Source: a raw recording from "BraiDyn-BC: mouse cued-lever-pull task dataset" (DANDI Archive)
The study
Water-restricted, head-fixed mice learned over 15 sessions to pull a lever with the right forelimb within 1 s of a tone and hold it for a water drop, while the dorsal cortex was imaged. The collection links cortex-wide activity to movement and learning.

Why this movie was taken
It is one excerpt among many, not chosen for its content, from training day 4 (96 of 125 trials rewarded). Male VGluT1-Cre::Ai162 mouse, 114 days old, awake; GCaMP6s in excitatory neurons, imaged through intact skull, reports population calcium, not single cells. Olfactory bulbs top, visual cortex bottom, left hemisphere left. Left panel: blue-excited fluorescence, fixed contrast, gamma 0.8. Right: blue minus violet dF/F against each pixel's 25th percentile in the clip, -3.5% (black) to +27.9% (white); some blood-flow signal remains on vessels. Clip 0-59.4 s, 199 frames, each averaging 9 raw frames (about 0.3 s), so faster events blur. Scale not recorded. Tones with successful pulls: 3.8, 20.2, 36.4 s; water: 4.4, 20.7, 36.9 s; tone with too short a pull: 58.8 s. Other lever pulls occur between trials; licks about 4.5-6.4, 20.3-22.5, 27.2, 30.8-31.2, 36.6-38.0 and from 59.0 s.

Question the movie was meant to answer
How does activity across the dorsal cortex relate to tones, pulls, licking, water and body movement?

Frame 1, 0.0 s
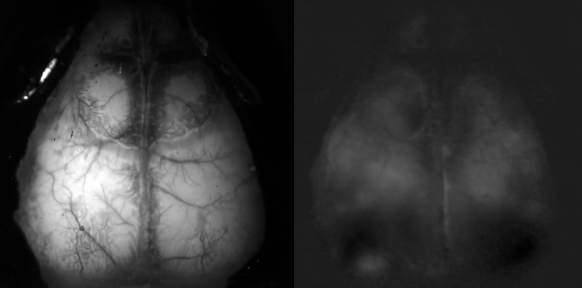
The dorsal cortex of an awake mouse is seen here through intact skull, with frontal motor areas in front, somatosensory cortex behind and to the side, and visual cortex at the back. Excitatory VGluT1 neurons carry GCaMP6s, so when they spike and calcium enters, fluorescence rises; each pixel pools many cell bodies and much neuropil, and the indicator decays over roughly a second. Long-range and callosal connections link these areas, so activity often appears in both hemispheres together. The task asks how a tone, a right forelimb pull, water and licking recruit this network in a partly trained animal. In other work, the left motor and forelimb sensory cortex, opposite the working limb, is central to such pulls.

Now, nearly four seconds before the first listed tone, the cortex is not silent. Moderate calcium elevation spans somatosensory cortex on both sides, while frontal cortex is only weakly raised. Lateral visual regions sit below their own reference level, except for a small active patch in left posterior cortex. No lever pull or lick is listed, but the load sensor reports slightly above-average body movement for these first 2 s (1.1 times the session mean), so limb or trunk movement and its feedback probably contribute; internal state cannot be excluded. The signal along the midline follows the sagittal sinus and is probably residual blood-flow signal, not neuronal firing.

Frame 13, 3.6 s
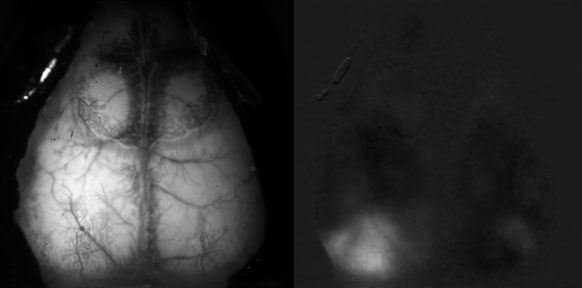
Before the tone, the cortex switches from broad sensorimotor activity to strong, localised visual activity. Excitatory populations in the somatosensory areas of both hemispheres weaken by 0.9 s, then rise again together with frontal cortex at 1.2-1.5 s, and quiet after 1.8 s, falling near reference by 3.0 s and slightly below by 3.6 s. The load sensor falls in step, from about the session average in the first 2 s to half of it in the next 2 s. With no lever pull listed, less limb and trunk movement has probably reduced feedback-driven spiking, leaving the slow indicator to decay.

Left visual cortex then fires strongly: a small posterior patch, flickering since the start, becomes a large active territory between 3.0 and 3.6 s, while right visual cortex rises only weakly. The tone at 3.8 s cannot have started this, since the rise is under way by 3.3 s. Because left visual cortex mainly represents the right visual field, the asymmetry could reflect something seen on that side, an eye movement, or spontaneous activity; the frames cannot distinguish these.

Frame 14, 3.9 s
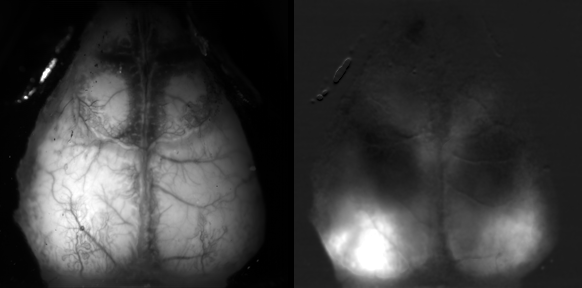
Around the tone, excitatory activity spreads from left visual cortex into a bilateral posterior and midline network, while the limb and trunk somatosensory areas stay quiet. Left visual cortex climbs further, its centre reaching the top of the display range, and right visual cortex now follows strongly, at about half the left's amplitude. Fainter calcium rises appear in both hemispheres along the midline, in retrosplenial and medial frontal cortex, and toward the lateral margins.

The left visual rise began before the tone, so the tone may add to it but did not start it. The new midline and lateral rises coincide with the tone, but they also coincide with the height of the visual event and could simply be its outer part. Arousal or orienting, auditory input near the lateral edge, or preparation for the pull listed from 4.1 s are other possibilities, and with roughly 0.3 s per frame these cannot be separated. Left forelimb sensorimotor cortex remains near or below reference, so no clear pull-related response is visible yet; callosal coupling may help recruit right visual cortex, but shared input could do the same.

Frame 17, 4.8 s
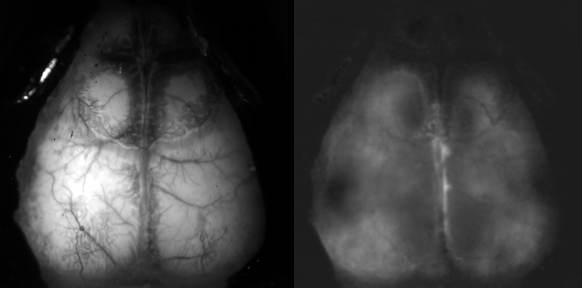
The cortex shifts from visual-dominated activity to a broad bilateral sensorimotor state as the mouse pulls and starts to drink. The lever pull is listed from 4.1 s, and in the next frame, at 4.2 s, frontal motor cortex of both hemispheres is already near three-quarters of its peak, while limb somatosensory cortex has covered only about half of its rise. That order fits motor drive ahead of limb feedback, though water at 4.4 s falls inside the same frame. Somatosensory cortex keeps climbing through 4.8 s, when pulling, limb feedback, reward and licking from 4.5 s overlap. Frontal and forelimb sensory cortex are about 1.4 times stronger on the left, opposite the pulling limb, but the limb and trunk area behind is nearly equal on both sides. The load sensor doubles to 2.1 times the session mean, so whole-body movement probably adds the bilateral part.

Visual cortex fades steadily on both sides, most steeply on the left, as expected if spiking dropped and GCaMP6s is clearing calcium. A left lateral patch, probably whisker cortex, returns to about its reference and so stands out as a gap in the raised cortex; it is not joining the pull-related activity.

The sudden rise along the sagittal sinus follows vessel outlines and comes with body movement, so a change in sinus blood is likelier than firing.

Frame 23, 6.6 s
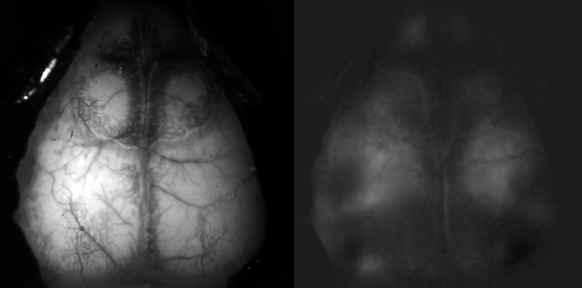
During drinking, excitatory activity contracts from the broad sensorimotor state to the somatosensory cortex of both hemispheres. The right limb and trunk region rises to a peak near 5.4-5.7 s, then eases. The left stays active, strongest in forelimb sensory cortex at about the same time, and a focus grows along its posterior edge, near the parietal border, from 6.0 s. The left forelimb peak fits feedback from the working right limb. The right limb and trunk peak, serving the left body, fits postural or whole-body movement better, and the load sensor reads twice the session mean over 4-6 s.

Frontal cortex fades from about 5.4 s, as the lever is released (pull listed to 5.5 s), although licking lasts until about 6.4 s, so its level follows the pull more than the licking. Visual cortex keeps declining to reference, and a right lateral visual patch falls below it, while a small left posterior focus reappears at 6.3-6.6 s, perhaps local visual or spontaneous firing.

The left olfactory bulb brightens gradually, possibly through sniffing-related input, though blood flow could contribute. The sinus signal largely subsides by 5.7 s, consistent with a transient vascular effect of movement.

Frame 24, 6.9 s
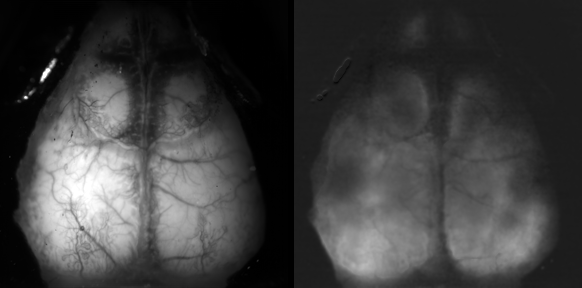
The cortex adds strong posterior activity to its fading sensorimotor state within one 0.3 s frame, about half a second after the last lick and with no tone. Excitatory populations in visual cortex of both hemispheres rise together from near reference to about 15%, including right lateral territory that had been below reference. The small left posterior focus at 6.3-6.6 s may have been the beginning of this. Unlike the left-led rise before the tone, this one is nearly symmetric, so shared drive is plausible: an eye movement, a visual change, or an arousal shift as drinking ends.

Retrosplenial and medial frontal cortex rise more weakly. Limb and trunk somatosensory cortex has not yet quieted; it keeps its level and merely loses contrast as the tissue around it brightens, while frontal motor cortex falls further. A left parietal-border focus also remains.

The sinus and large veins now stand out dark against raised tissue, as expected if the neuropil gains calcium signal and blood does not. Outlines at the skull-edge reflections show a very slight shift of the image, far too small to produce a rise of this size.

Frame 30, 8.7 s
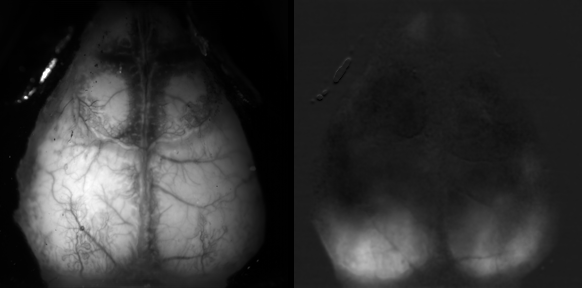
The cortex settles into a visual-dominated state while its sensorimotor network falls quiet, much as it did before the tone. Excitatory populations in visual cortex of both hemispheres surge to the top of the display range at 7.2-7.8 s, then decline gradually but remain well raised at 8.7 s, more on the left. The slow decline, taking over a second to halve, suggests that firing continues beyond the surge instead of stopping at once.

Somatosensory and lateral frontal cortex dim from 7.2 s and reach or dip below reference by about 8.1-8.4 s. Medial frontal strips on both sides hold on until 7.5 s and retrosplenial cortex fades more gradually, so this midline network takes part only briefly. No licks or pulls are listed, and the load sensor falls from 1.1 over 6-8 s to 0.5 over 8-10 s, so the mouse is growing still, cutting motor drive and limb feedback, while vision or spontaneous activity engages visual cortex. Delayed blood-volume change could deepen the frontal dip.

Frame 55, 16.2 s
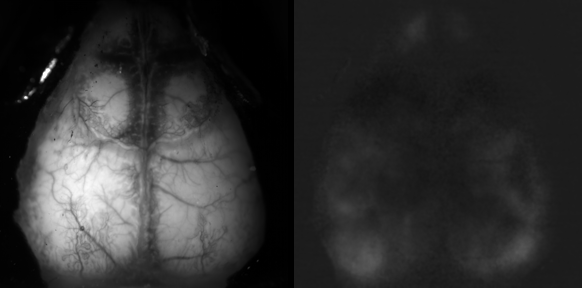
The cortex passes through three bilateral sensorimotor bouts without tone, lick or water, each just after a brief lever pull. Visual cortex has fallen to about a third of its surge by 9.6 s, but both sides stay moderately active until about 11.4 s, the right now stronger. Limb somatosensory cortex jumps at 10.2 s, just after the pull at 9.8-10.0 s. By 11.1 s activity has moved to medial frontal cortex and lateral, probably whisker and face, somatosensory cortex, as limb activity wanes. A second bout at 12.6-12.9 s, after the pull at 12.3-12.5 s, centres on limb and trunk cortex of both hemispheres. A third, weaker one at 15.3-15.9 s follows the pull at 15.1 s. These bouts resemble the rewarded state at lower amplitude, so neither tone nor reward is needed to produce it. The load sensor near 1 fits modest movement.

Between bouts, at about 12.0 and 13.8-14.7 s, the sensorimotor network is near reference, and weak lateral visual foci persist on both sides through 16.2 s. A bright sinus line accompanies each bout, probably a blood-flow effect of movement. The olfactory bulbs wax and wane, dimming near 12 and 15 s, so their brightening is not specific to drinking.

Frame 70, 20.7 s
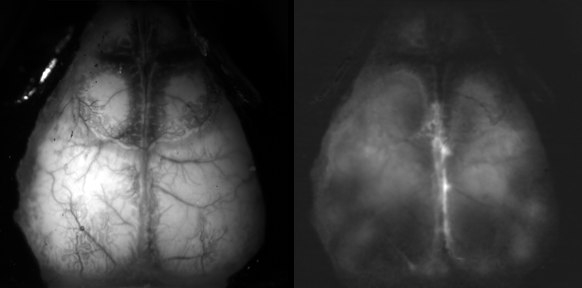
The cortex goes from a deep lull through a small movement-related bout into its second task-related sensorimotor state. At 16.8-17.7 s most of both hemispheres falls below reference, sparing a left visual focus, while the load sensor shows the mouse almost motionless (0.1 over 16-18 s); excitatory firing has probably dropped, with blood-volume change possibly deepening the dip. Limb and trunk somatosensory cortex then rises on both sides, weakly at 18.3 s and clearly at 19.2-19.8 s. No lever pull is listed there, but the load sensor climbs to 1.6, so a postural or other body movement is the likely cause. This bout is already easing at 20.1 s.

From 20.4 s, as tone and pull at 20.2 s and licking from 20.3 s overlap, somatosensory and frontal motor cortex rise together, the frontal share now much larger than in the preceding bout. Water arrives at 20.7 s, after the rise has begun, so it cannot have started it. Visual cortex is only weakly active beforehand, so strong visual activity is not needed for a successful pull.

The sinus again brightens sharply at movement onset, probably through a change in sinus blood.

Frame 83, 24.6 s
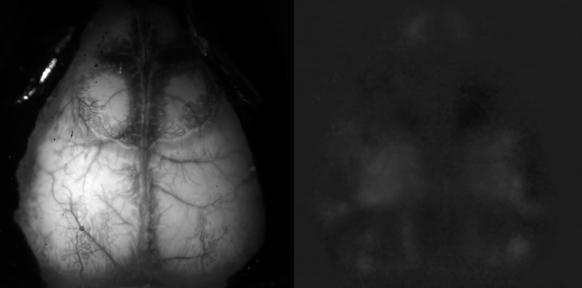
The sensorimotor state peaks early in drinking and then winds down from front to back, repeating much of the first trial's sequence. Excitatory populations in frontal motor and forelimb sensory cortex are strongest at 21.0 s, just after water, and stronger on the left, opposite the pulling limb. The right limb and trunk region peaks around 21.3 s and eases from 21.9 s. Frontal cortex weakens from 21.6 s although the pull lasts to 22.3 s and licking to about 22.5 s, whereas somatosensory activity outlasts both. The load sensor still reads 1.9 times the session mean over 22-24 s, so continuing body movement and limb feedback probably sustain it. By 23.4-24.0 s activity is concentrated along the posterior somatosensory-parietal border, now on both sides.

Between 24.0 and 24.6 s most of this fades quickly, and right frontal cortex falls below reference; the load sensor drops to 0.2 over 24-26 s, so the mouse has become still.

Visual cortex dips, most on the right, then regains only weak foci by 24.6 s. Two seconds after licking, no surge like that at 6.9 s has appeared, so the end of drinking does not reliably trigger one. The olfactory bulbs, especially the left, brighten until about 23.4 s, possibly with sniffing.

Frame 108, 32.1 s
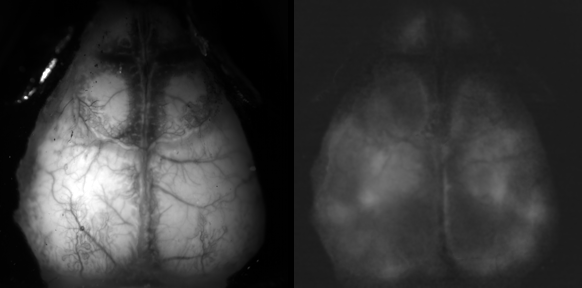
Without a tone or water, the cortex runs through two bilateral sensorimotor bouts, each tied to lever pulling and body movement and separated by a lull. Before them, with the mouse nearly motionless (load 0.2 over 24-26 s), visual cortex brightens modestly on both sides by 25.8 s, more on the right, and retrosplenial cortex joins faintly by 26.1 s.

Somatosensory populations begin to rise at 26.7 s, before the pull and lick listed at 27.2 s, and load over 26-28 s averages 1.7. Preparation or a wider body movement may therefore lead the pull. Limb and trunk cortex peaks at 27.3-27.6 s, frontal cortex at 27.6-27.9 s, and lateral, probably whisker and face, cortex by 28.2 s, as visual cortex fades. By 29.7 s nearly everything is at or below reference except a right visual focus. The second bout starts at 30.6 s, after a brief pull at 30.3 s, and peaks near 31.2-31.5 s during the longer unrewarded pull at 30.8-31.4 s and its licks. By 32.1 s it concentrates in limb and trunk cortex and its posterior border, with weak visual recovery.

The sinus brightens early in each bout and then fades, probably a blood-flow effect of movement.

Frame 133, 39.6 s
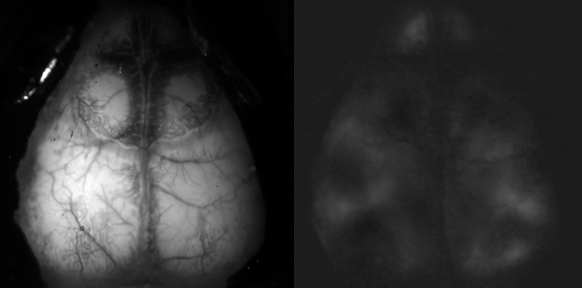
The cortex falls quiet, then enters its third rewarded sensorimotor state from a calm baseline. The second bout weakens by 33.0 s, when left visual cortex dips below reference, and a small limb and trunk bout follows at 33.3-33.6 s with no pull listed. By 34.5 s it is over, and the load sensor reads 0.1 over 34-36 s. Visual populations become active, first on the right and by 35.1 s on both sides. Small lateral foci, probably whisker somatosensory cortex, also appear before the tone at 36.4 s, perhaps with whisking.

Somatosensory cortex begins to rise in the frame containing the tone, and frontal cortex follows closely through 37.2 s, with the pull from 36.6 s and water at 36.9 s overlapping. Somatosensory activity peaks at 38.1-38.4 s, as the pull and licking end, and is stronger on the right, the side of the working limb; posture or left-body movement therefore probably contributes (load 1.9). Visual cortex brightens briefly then too, and the olfactory bulbs reach their highest level so far, possibly with sniffing. Frontal cortex stays raised until the lever is released at 38.1 s, so it follows the pull more than the licking.

By 39.6 s most activity has collapsed, leaving weak bands along the posterior somatosensory border and a right visual focus. The sinus flash at 36.9-37.2 s again accompanies movement onset.

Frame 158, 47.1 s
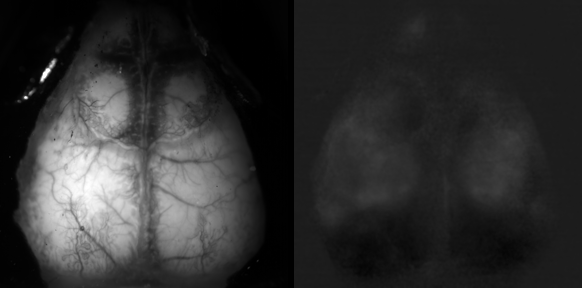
With no tone, water or lick listed, the cortex moves from a brief visual state during stillness into a run of pull-linked sensorimotor bouts. At 40.8 s excitatory populations in lateral visual cortex are active, most strongly on the right, with faint medial frontal foci, while limb and trunk cortex sits below reference and the load sensor reads 0.1. Brief pulls at 41.7 and 42.0 s then bring a broad frontal and somatosensory rise, peaking at 42.3 s. It is clearly stronger in left forelimb sensory cortex (11% against 7% on the right) and left motor cortex (10% against 4%), opposite the pulling limb.

Frontal cortex then fades while somatosensory activity persists, with a left forelimb focus that revives by 44.1 s after the pull at 43.7 s. Activity recovers again at 45.0-45.3 s, without a listed pull, weakens at 45.9 s, and returns on both sides by 46.8 s after the pull at 46.2-46.4 s. Above-average load (1.6, then 1.5) over 42-46 s fits continued movement and feedback.

Left visual cortex dips below reference by 41.1 s; both sides are low from about 42.6 s through 47.1 s. Such a sustained bilateral dip probably combines reduced firing with blood-volume change; their shares cannot be separated here.

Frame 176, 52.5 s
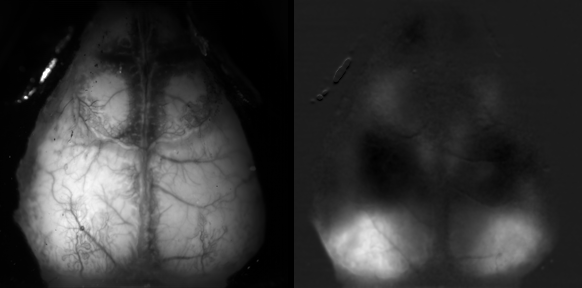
The cortex leaves its sensorimotor state and swings into separate visual episodes while the mouse is mostly still, with no tone, water or lick listed. Somatosensory activity has collapsed by 48.0 s, and the load sensor reads 0.1 over 48-50 s. Visual populations return by 48.9 s, first on the right, then surge on both sides at 49.2 s together with medial frontal strips and retrosplenial cortex. The surge halves by about 49.8 s and is over by 50.1-50.4 s, when the centre of visual cortex on both sides, and somatosensory cortex beyond it, fall far below reference. A weaker return at 50.7 s engages mainly the surround of that centre, so surrounding visual areas or other parts of the visual-field map lead there.

A lever pull at 50.7 s is followed by only small bilateral limb or trunk foci at 51.0-51.6 s, much weaker than after earlier pulls. By 52.5 s visual cortex surges strongly again, beginning on the left at 52.2 s and filling the centre, while limb and trunk cortex drops below reference. This opposition suggests a quiet state with little limb feedback, though blood volume may deepen the dips. Its occurrence far from drinking further weakens the idea that the end of drinking triggers such surges.

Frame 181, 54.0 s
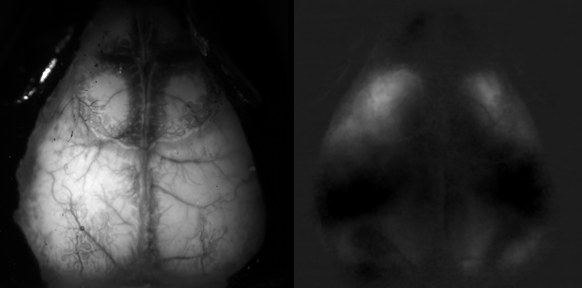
The cortex swings from the visual surge to a frontal and anterolateral state while the mouse is nearly motionless (load 0.1 over 52-54 s), without a listed tone, pull, lick or water. Excitatory visual populations peak at 52.8 s, with weaker midline activity, then fall steeply by 53.4 s and leave only patches by 54.0 s. The signal halves about every 0.3 s, close to the fastest GCaMP6s half-decays in other transgenic mice (0.36-0.65 s, PMC4177405), so visual firing must have stopped almost at once; blood-volume change could add to the fall.

Frontal motor cortex, faintly active already at 52.5 s, strengthens on both sides to a peak at 53.7-54.0 s and extends into anterolateral, probably mouth or face, cortex, nearly twice as strong on the left. With so little body movement, preparation to move is a good candidate: in other head-fixed mice motor cortex activates about 2 s before spontaneous limb movements (PMC9671502). Small jaw or facial movements remain possible.

The dip in limb and trunk cortex persists and spreads laterally and posteriorly, probably into whisker and parietal cortex. Unlike earlier sensorimotor bouts, frontal activity rises here while much of somatosensory cortex is low, so the two can separate; whisking less, or local suppression, could contribute.

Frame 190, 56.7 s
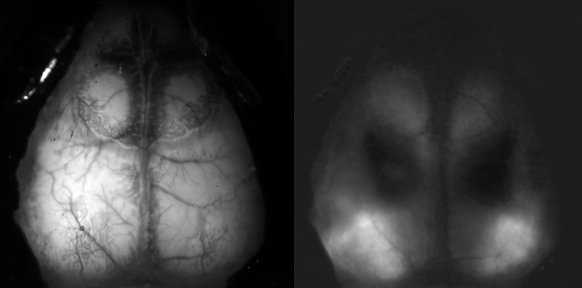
The cortex passes from the frontal state through a brief, weak sensorimotor bout into a lull, then surges in visual cortex about 2 s before the next tone. A lever pull is listed at 54.4 s, and by 54.6 s limb and trunk populations rise on both sides, peaking at 54.9 s with the sinus flash seen at earlier bouts, while the frontal peak has already eased from its height. Frontal activity thus led this uncued pull by more than a second, which fits motor preparation followed by limb feedback. Activity weakens by 55.2-55.5 s, leaving posterolateral foci, perhaps whisker or lateral visual cortex, while the left olfactory bulb brightens, possibly with sniffing.

At 56.4 s most areas are at or below reference, except a small left limb or trunk focus and weak visual foci, and the load sensor is low (0.5 over 56-58 s). Within one 0.3 s frame, visual populations then surge on both sides, and medial frontal cortex rises more weakly, while limb and trunk cortex stays low. Shared visual input, an eye movement or an arousal shift could synchronise them. A faint skull-edge outline reappears, but the shift it marks is far too small to matter for the regional pattern.

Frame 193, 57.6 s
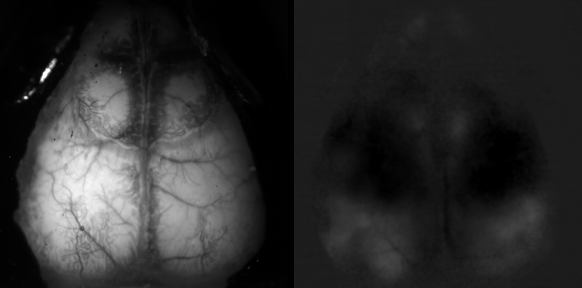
The visual surge ends within a second and the cortex drops into a deep lull, about 1.2 s before the next tone. At 57.0 s excitatory populations in visual cortex remain strongly active on both sides, while frontal, retrosplenial and lateral populations rise further. Even the low limb and trunk region lifts, so a shared signal is added to the regional pattern.

By 57.3 s visual and frontal cortex have fallen steeply, and by 57.6 s only weak visual activity and small medial frontal foci remain. Limb and trunk cortex sinks far below reference on both sides, and the dip spreads into lateral, probably whisker, cortex. The visual signal more than halves in each 0.3 s, as fast as after the 52.8 s surge, so firing has probably stopped abruptly; the fall below reference over so wide an area may also include reduced background firing and blood-volume change. This surge is much briefer than that at 6.9-8.7 s, so visual episodes need not be sustained. No pull or lick is listed here, so stillness may again favour the lull. The olfactory bulbs brighten faintly, perhaps with sniffing.

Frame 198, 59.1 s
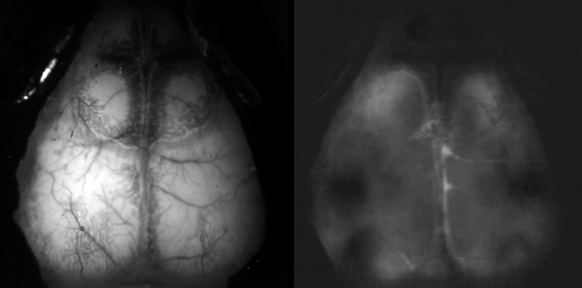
The cortex swings from its deepest lull through a visual surge into a frontal-led sensorimotor state as the tone, a too-short pull and licking arrive. At 57.9-58.2 s limb, trunk and whisker cortex lie far below reference, with only a left visual focus persisting; reduced firing and blood-volume change probably combine. In the frame at 58.5 s, which ends about when the tone at 58.8 s begins, visual populations surge on both sides with medial frontal strips, so the tone did not start this surge.

At 58.8 s, the frame that holds tone onset and the start of the pull at 58.9 s, frontal motor cortex rises, more on the left, while limb and trunk cortex is still low and visual activity falls. Only by 59.1 s does limb and trunk cortex recover, with frontal cortex higher still and the sinus flash seen at earlier bouts. This order fits motor drive before limb feedback, as around the uncued pull at 54.4 s. No water is listed here, so reward is not needed. A visual surge also preceded the first successful pull, so it does not predict success.

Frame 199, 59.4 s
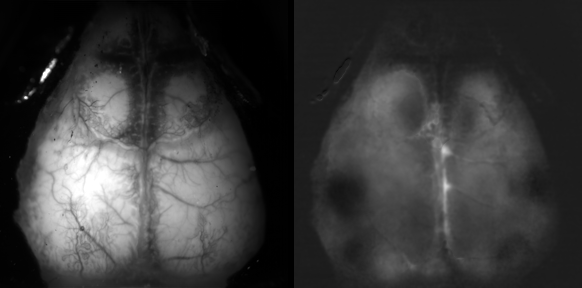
The cortex continues from a frontal-led state into a broader sensorimotor one, about 0.6 s after the tone, as the pull from 58.9 s and licking from 59.0 s go on. Excitatory populations in limb and trunk somatosensory cortex nearly double within one frame in both hemispheres, and forelimb motor cortex and the anterolateral margin also rise, while the anterior frontal peak levels off, still clearly stronger on the left. Limb cortex is now catching up with the frontal areas. This extends the frontal-then-somatosensory order, as expected if limb and mouth feedback follows motor drive, though tone, pull and licking overlap too closely to separate.

The right lateral dip, probably in whisker cortex, shrinks to about reference, but the left persists just below it, so recovery is uneven; local suppression or blood volume could hold it down. Visual cortex stays weak. The sinus brightens further, again probably through a change in sinus blood with movement.

With no water listed, this early state resembles the rewarded trials. The clip ends before it shows whether missing reward shortens the later somatosensory phase.

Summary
Excitatory neurons across the dorsal cortex work as linked regional networks, usually active in both hemispheres together. Over this minute the mouse's cortex alternated mainly between two states: a frontal and somatosensory state that appeared when the mouse moved, and a visual state, sometimes joined by medial frontal and retrosplenial cortex, that mostly appeared when it did not. Quiet lulls separated them (16.8-17.7, 29.7, 57.6-58.2 s).

Sensorimotor activity accompanied all three rewarded trials (about 4.2-6.6, 20.4-24, 36.6-39 s) and the failed pull (58.8-59.4 s). Smaller bouts followed brief uncued pulls (10, 12.6, 15.3, 27.3, 31, 42.3, 44.1, 46.8, 54.6 s) or body movement without a pull (19.5 s). Visual surges came before the first tone (3.0-3.9 s), after drinking (6.9-8.7 s), far from trials (49.2, 52.5-52.8 s) and shortly before the last tone (56.7-57.0, 58.5 s). At 54.0 s frontal cortex was active while somatosensory cortex was deeply low, so the sensorimotor network can split. Spiking changes probably drive these shifts, with blood volume adding to the signal, above all along the sinus; image shifts were too small to explain them.

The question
Partly. Body movement is the best single correlate: in 2 s averages, forelimb, limb and trunk somatosensory activity tracked the load sensor closely (correlation about 0.86-0.89), whereas visual cortex did not (-0.1 to -0.2). Somatosensory tracking was similar (about 0.8-0.9) in two other sessions from this mouse. Most lever pulls, cued or not, brought bilateral frontal and somatosensory activity, so neither tone nor water is required; the pull at 50.7 s brought little. The right-limb pull left a modest bias: left forelimb sensory cortex exceeded the right after most pulls (about 11 against 7% at 42.3 s, but reversed in the third trial), while the limb and trunk area behind was about equal or stronger on the right. Somatosensory activity outlasted licking near 23 s while movement continued, and collapsed when the mouse became still. Tone, pull and licking overlap within a few frames, so their separate contributions cannot be resolved. Three successes and one failure cannot establish effects of outcome or learning.

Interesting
1. Visual surges recur without listed events, often with low limb and trunk activity and little movement (8.7, 49.2, 52.5, 57.0 s). They could mark quiet wakefulness, eye movements or visual input. I am fairly confident of the pattern here, not its cause; on another day this mouse also had a large visual rise during movement, so stillness is not required. Pupil and face video, and recordings in darkness, would test this.

2. From 52.8 s, with the mouse still, bilateral frontal and anterolateral cortex became active while limb, trunk and probably whisker cortex fell below reference; a lever pull came at 54.4 s and limb cortex rose by 54.6 s. This could reflect motor preparation with sensory suppression. In other mice, focal frontal activity survives when anticipatory movement is accounted for (PMC8285666). I am fairly sure of the sequence, unsure of suppression, and it is one event. Averaging many uncued pulls, whisker tracking and inhibitory-neuron imaging would help.

3. The olfactory bulbs brighten around drinking (6.6, 23.4, most at 38.1 s) but also at other times, perhaps tracking sniffing. Confidence is low because blood flow could contribute. Simultaneous respiration recording and a calcium-insensitive fluorophore control could separate these explanations.

